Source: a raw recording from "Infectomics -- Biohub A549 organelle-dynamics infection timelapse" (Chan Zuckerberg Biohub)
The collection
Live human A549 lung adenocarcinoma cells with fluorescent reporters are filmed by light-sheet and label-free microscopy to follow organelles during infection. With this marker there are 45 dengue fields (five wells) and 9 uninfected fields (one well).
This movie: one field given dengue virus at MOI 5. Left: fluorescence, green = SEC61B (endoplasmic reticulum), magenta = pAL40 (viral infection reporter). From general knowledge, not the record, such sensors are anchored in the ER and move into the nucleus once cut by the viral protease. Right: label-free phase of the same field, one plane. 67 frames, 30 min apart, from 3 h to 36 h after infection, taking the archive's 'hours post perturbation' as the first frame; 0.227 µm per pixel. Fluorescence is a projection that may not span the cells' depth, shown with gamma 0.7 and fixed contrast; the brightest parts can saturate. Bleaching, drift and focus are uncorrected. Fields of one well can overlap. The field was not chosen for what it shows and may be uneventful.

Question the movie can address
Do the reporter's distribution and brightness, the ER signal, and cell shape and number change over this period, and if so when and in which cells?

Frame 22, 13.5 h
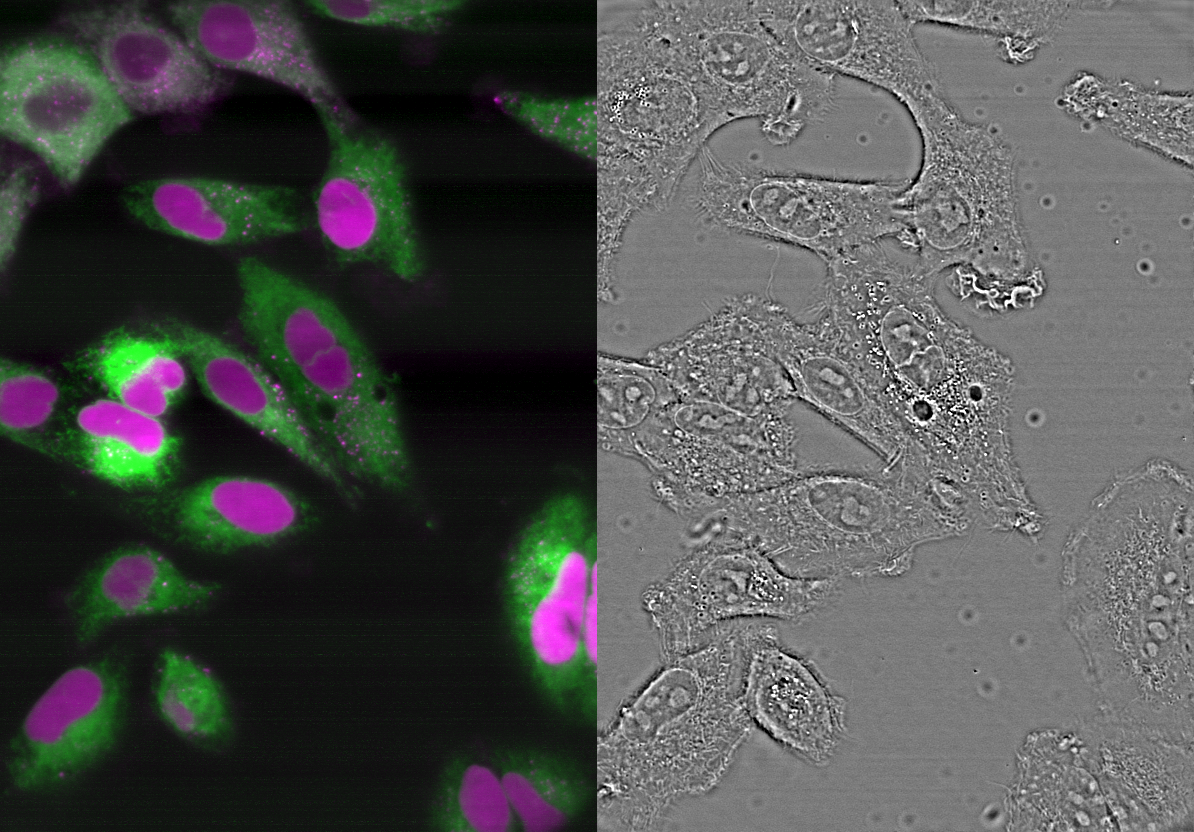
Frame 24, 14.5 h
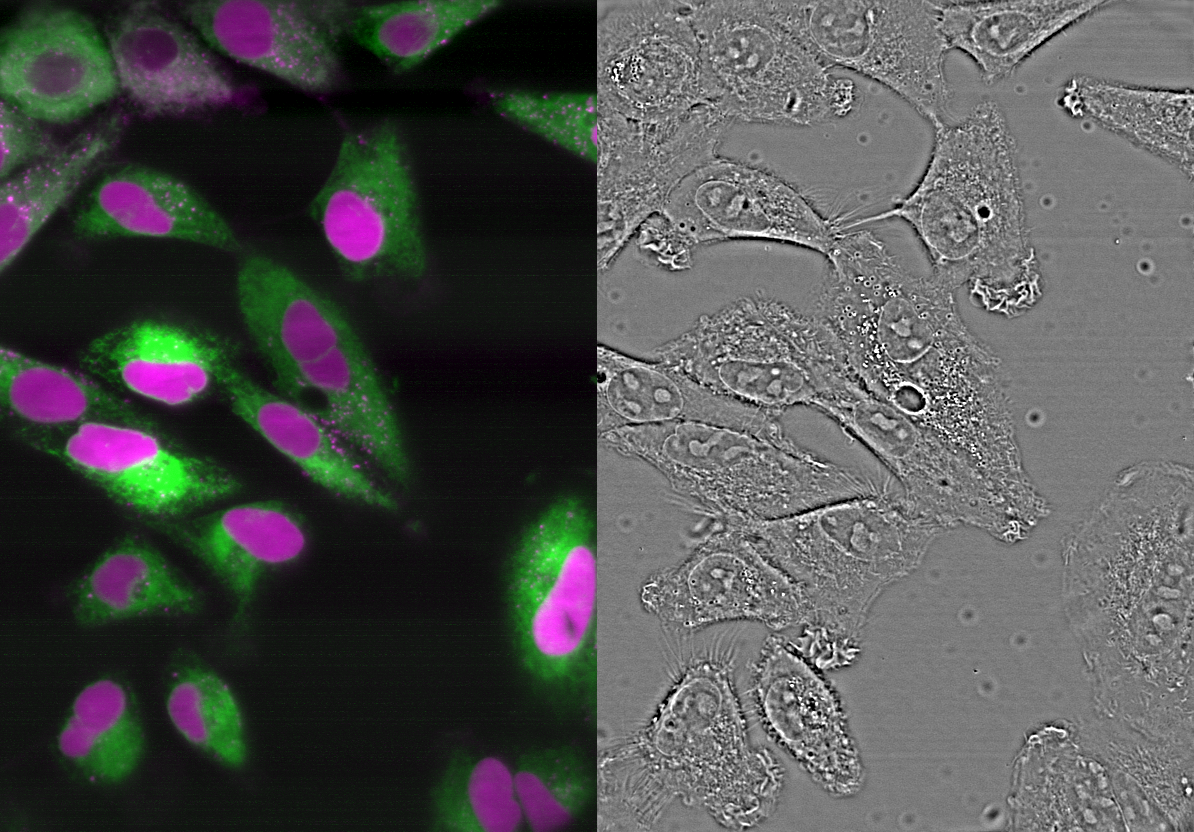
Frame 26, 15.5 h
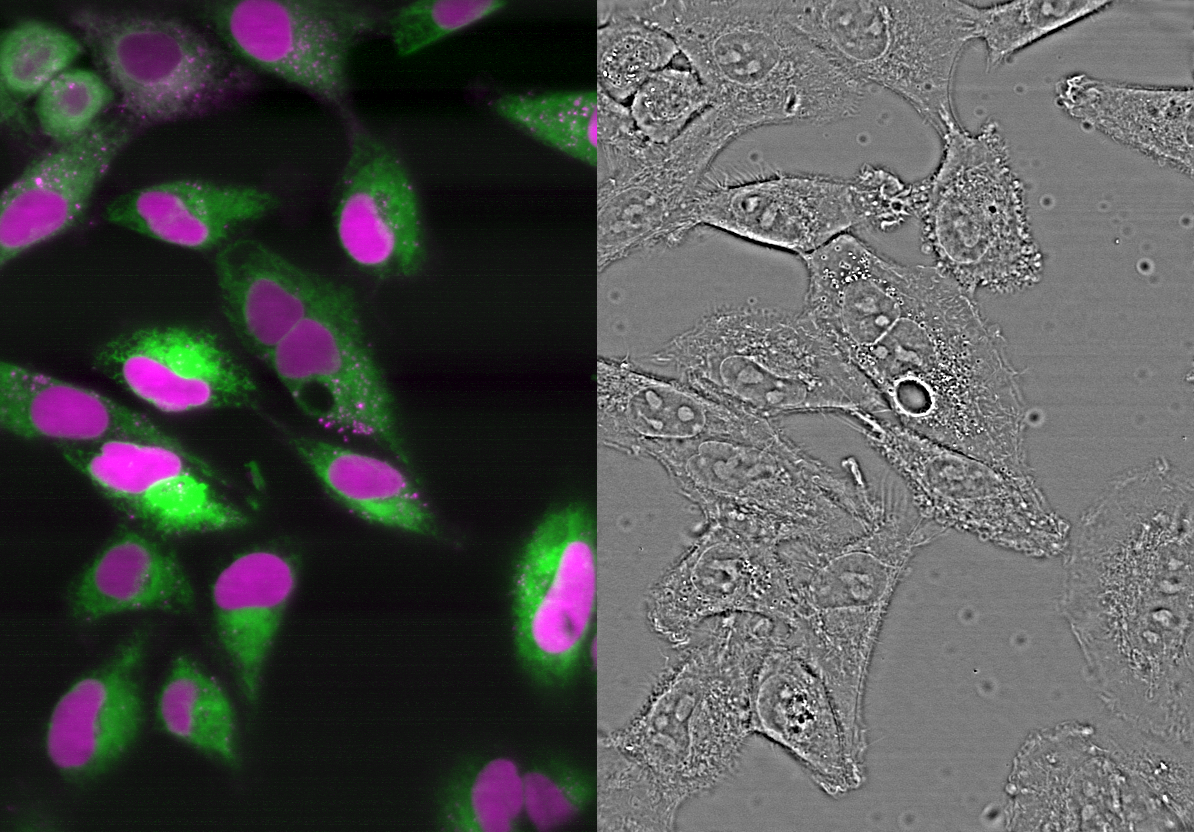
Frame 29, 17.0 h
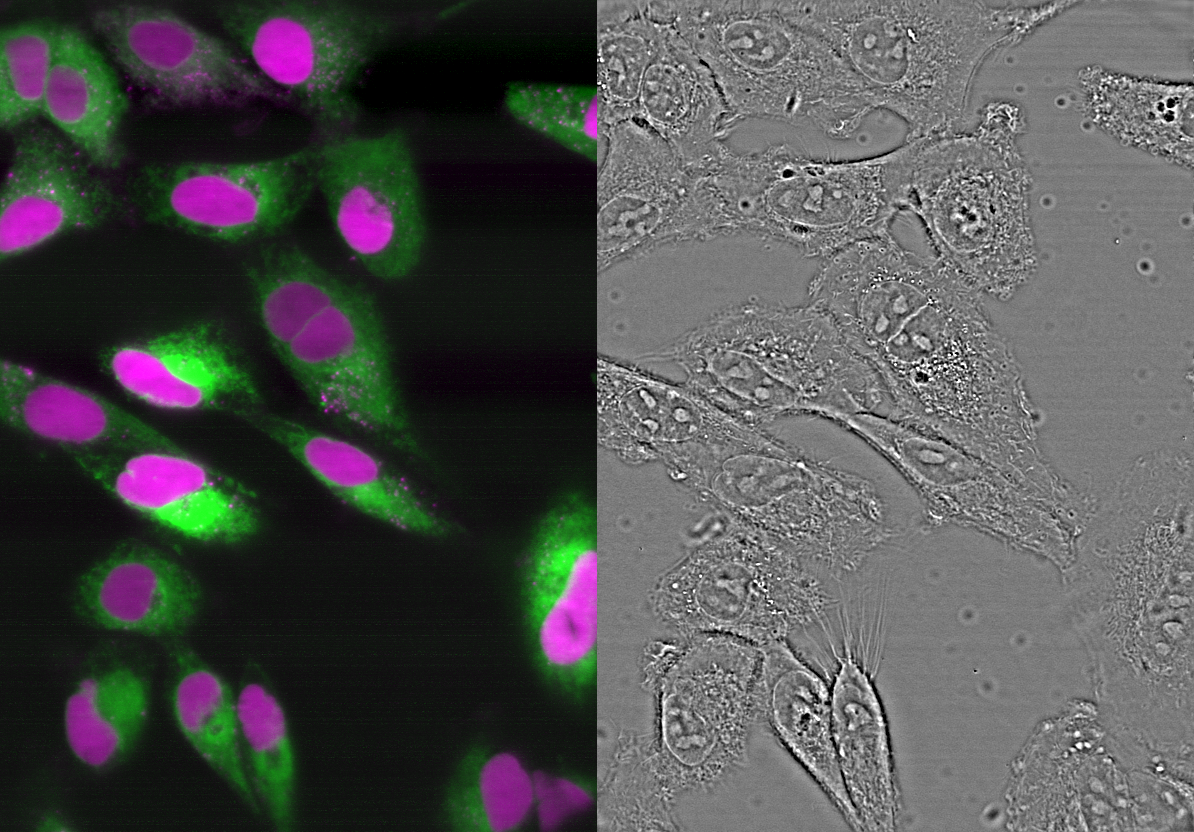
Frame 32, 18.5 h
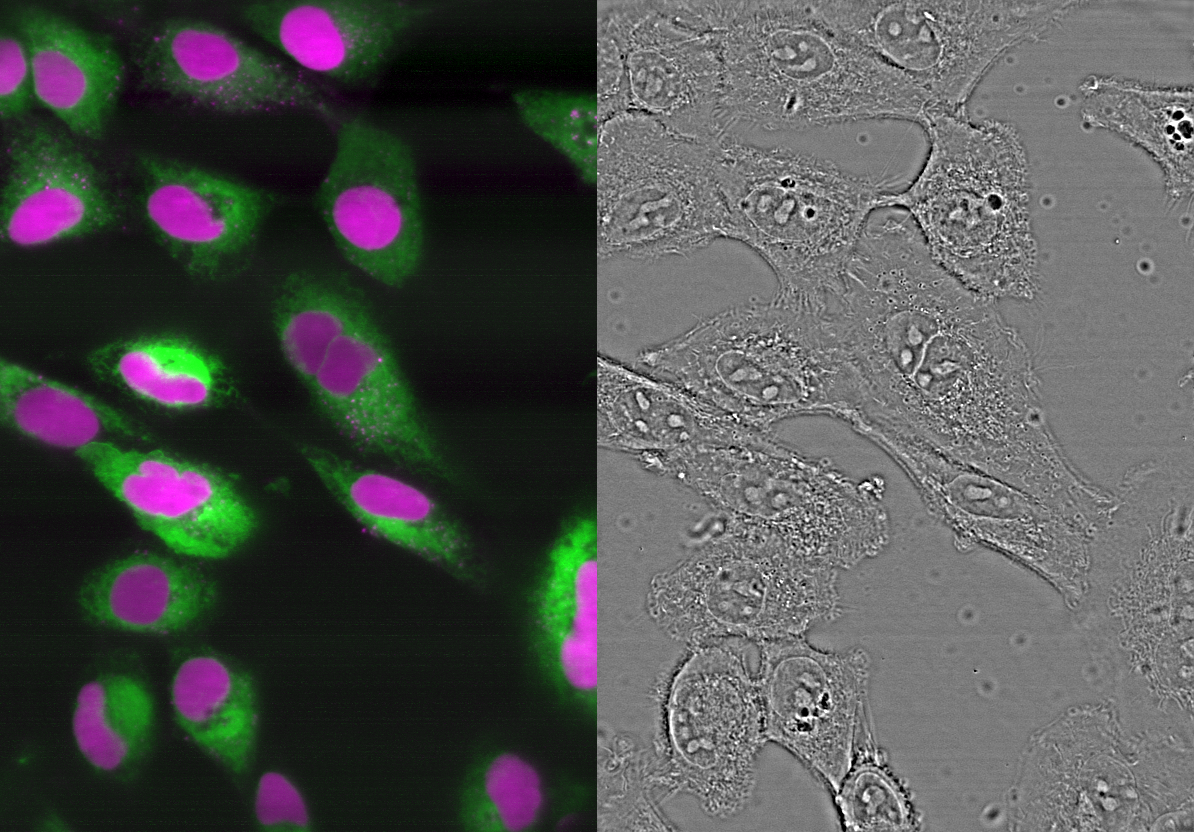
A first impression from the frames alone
A reporter-dim cell turns positive only after it divides. Frames: the mother keeps a dim pAL40 nucleus while neighbours fill theirs. It is round at 15.0 h and has two daughters at 15.5 h with weak nuclei, and these brighten progressively through 17.0-18.5 h. Notes: at least one daughter reached about twice the mother's nuclear concentration, which simple inheritance explains poorly. Inference: mitosis may remove a block, for example by mixing virus, protease and ER-anchored sensor as the ER reorganises, or by exposing cut fragment to new nuclei. Chance onset near division, slow import and compact nuclei are alternatives. Refilling elsewhere within about an hour makes slow import less attractive.

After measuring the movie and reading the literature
Division near infection signal looks like coincidence
A dengue-exposed cell divided just before its infection reporter lit up in both daughters, but across 15 dividing lineages in four infected fields the reporter came on within two hours of division in 7, against 6.7 expected from the timing of the whole field, so division does not look like the trigger.

The scene is real. A bright-ER cell at the upper left enters mitosis at 15.0 h with a dim nucleus, is two cells at 15.5 h, and the daughters' nuclei brighten for hours. Linearised nuclear pAL40 is 0.15-0.17 in the mother, 0.36 in the tracked daughter by 16.5 h and 0.66 by 19.5 h.

The proposed meaning, that mitosis lifts a block, came out against in the test it needs. I scored 15 dividing lineages in four infected fields and asked how many should switch soon after mitosis given how fast each field was switching anyway. Seven did so within 2 h; 6.7 were expected. Among the ten with clearly negative mothers it was two, against 3.3. Their daughters waited about 1.5 to 10 h, and sisters were sometimes hours apart; a B2 pair born near 6 h stayed dark until about 14 h. In three measured uninfected divisions no nucleus turned positive.

The case itself is ambiguous. Between 12.0 and 14.5 h, before rounding, the mother's nucleus-to-cytoplasm ratio rose from 0.48 to 1.15 while the ER ratio stayed near 0.3. That fits an ER-held sensor starting to be cut. But it came from cytoplasmic loss; her nucleus did not brighten, as it did before mitosis in four other mothers, so rounding or turnover remain possible. An adjacent cell not dividing at the time, born about 6.5 h earlier, made the same transition equally fast.

Whole-cell reporter in the daughters (1934-2169) does not exceed what the interphase mother held (2427-2799), so emptying the cytoplasm into the nuclei could supply most of the rise. The projection exaggerates the dip at mitosis, because a rounded cell leaves the imaged depth, and the frame edge clips this cell; the red/ER recovery after mitosis (0.53 to 0.76) may partly be that. Projection alone does not explain nuclei that brighten while enlarging.

Two results lean the other way: red/ER did rise after division, and all five lineages whose mothers were already shifting crossed threshold within an hour, more than the roughly 2.6 expected, though they were picked for being close. A small push, or dispersal and re-import of already cut reporter, is therefore not excluded.

Best account: coincidence with a field-wide switch between about 9 and 14 h, about 80%. Onset of this class of reporter near 8 h is published (PMC9640912). What is new is only a small negative check. Cause and mechanism are untested; the claim covers 15 lineages, hand-scored at 30 min sampling.

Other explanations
MITOSIS REMOVES A BLOCK (~5%). For: daughters brighten within 30-60 min and the mother's nucleus was dim. Against: 7 of 15 within 2 h versus 6.7 expected, 2 of 10 versus 3.3 for clearly negative mothers; daughters of those 10 wait about 1.5 to 10 h, and sisters can be hours apart.

MITOSIS REDISTRIBUTES AND REVEALS REPORTER ALREADY CUT (~12%; compatible with the leading view as a contribution). For: in lineages whose mother was filling, nuclear red disperses at metaphase and returns within 1-2 frames; all 5 such lineages cross the threshold within 1 h. Against as a full account: N rises for over 4 h (f26-f34), so import or cleavage continues.

IMAGING ARTEFACT as a full account (~3%). For: totals fall at rounding, and new nuclei are compact. Against: N keeps rising while nuclear area grows from about 1380 px at f27 to 2198 px at f34.

DIVISION WITHOUT INFECTION: not seen in 3 of 3 uninfected divisions measured; only one uninfected field was opened.

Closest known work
Nearest, opened by keyword passages: PMC9640912, FlavER, an ER-anchored, NLS-bearing, protease-cleaved reporter with an ER marker in DENV-infected U2OS cells. Same: live single-cell nuclear accumulation from about 8 h, rising after, absent in mock. Differs: cells, construct, nothing on division in the passages returned. Left as new: only a negative check in A549 cells that onset does not cluster after mitosis in 15 lineages.

PMC12336820 (opened by keyword passages): FlavER variants; sheet- but not tubule-localised substrates are cleaved. A possible basis for an ER-reorganisation idea; no mitosis result in the passages returned.

PMC7354628 (not opened, a check abstract): DENV NS2B3 alters nuclear pore proteins; could affect import, not tested here.

PMC6146703 (not opened, a check abstract): adenovirus genomes partition at mitosis; different virus and mechanism.

Searches on dengue/RNA virus, mitosis, lineage and cell cycle returned nothing on flavivirus reporter onset triggered by division.

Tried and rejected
- Mother masks in a check (f18-f24) and a check (f22) leaked into the neighbour and are not used.
- Automatic linking gave only 4 unbroken rises, so the clustering test uses hand-scored onsets with population timing as the null instead of a full time-shuffle. The population includes dividing cells and fragments of over-split nuclei. In the main movie the 2 h window at f25 has expected value 1.0, so the target itself is uninformative there.
- Some tracks jump or merge sisters (target's second daughter after f32; B2 f6 and B3 f9 pairs); onsets were checked in strips and are good to a few frames. B2 f6 daughters were scored 26-28 but look grey from f24-25.
- Two B3 lineages (f8, f9) have daughter nuclei near N/C 1 soon after mitosis; a lower threshold would shorten their delays. The A4 f11 mother counted as negative has readings of 1.0-1.2 at f7-f9.
- Uninfected: automatic values of 1.9-2.3 were wrong objects and were discarded after checking strips; the disc measure gives 0.43-0.92.
- Two divisions (main f3, B3 f19) were not scored: tracks failed.

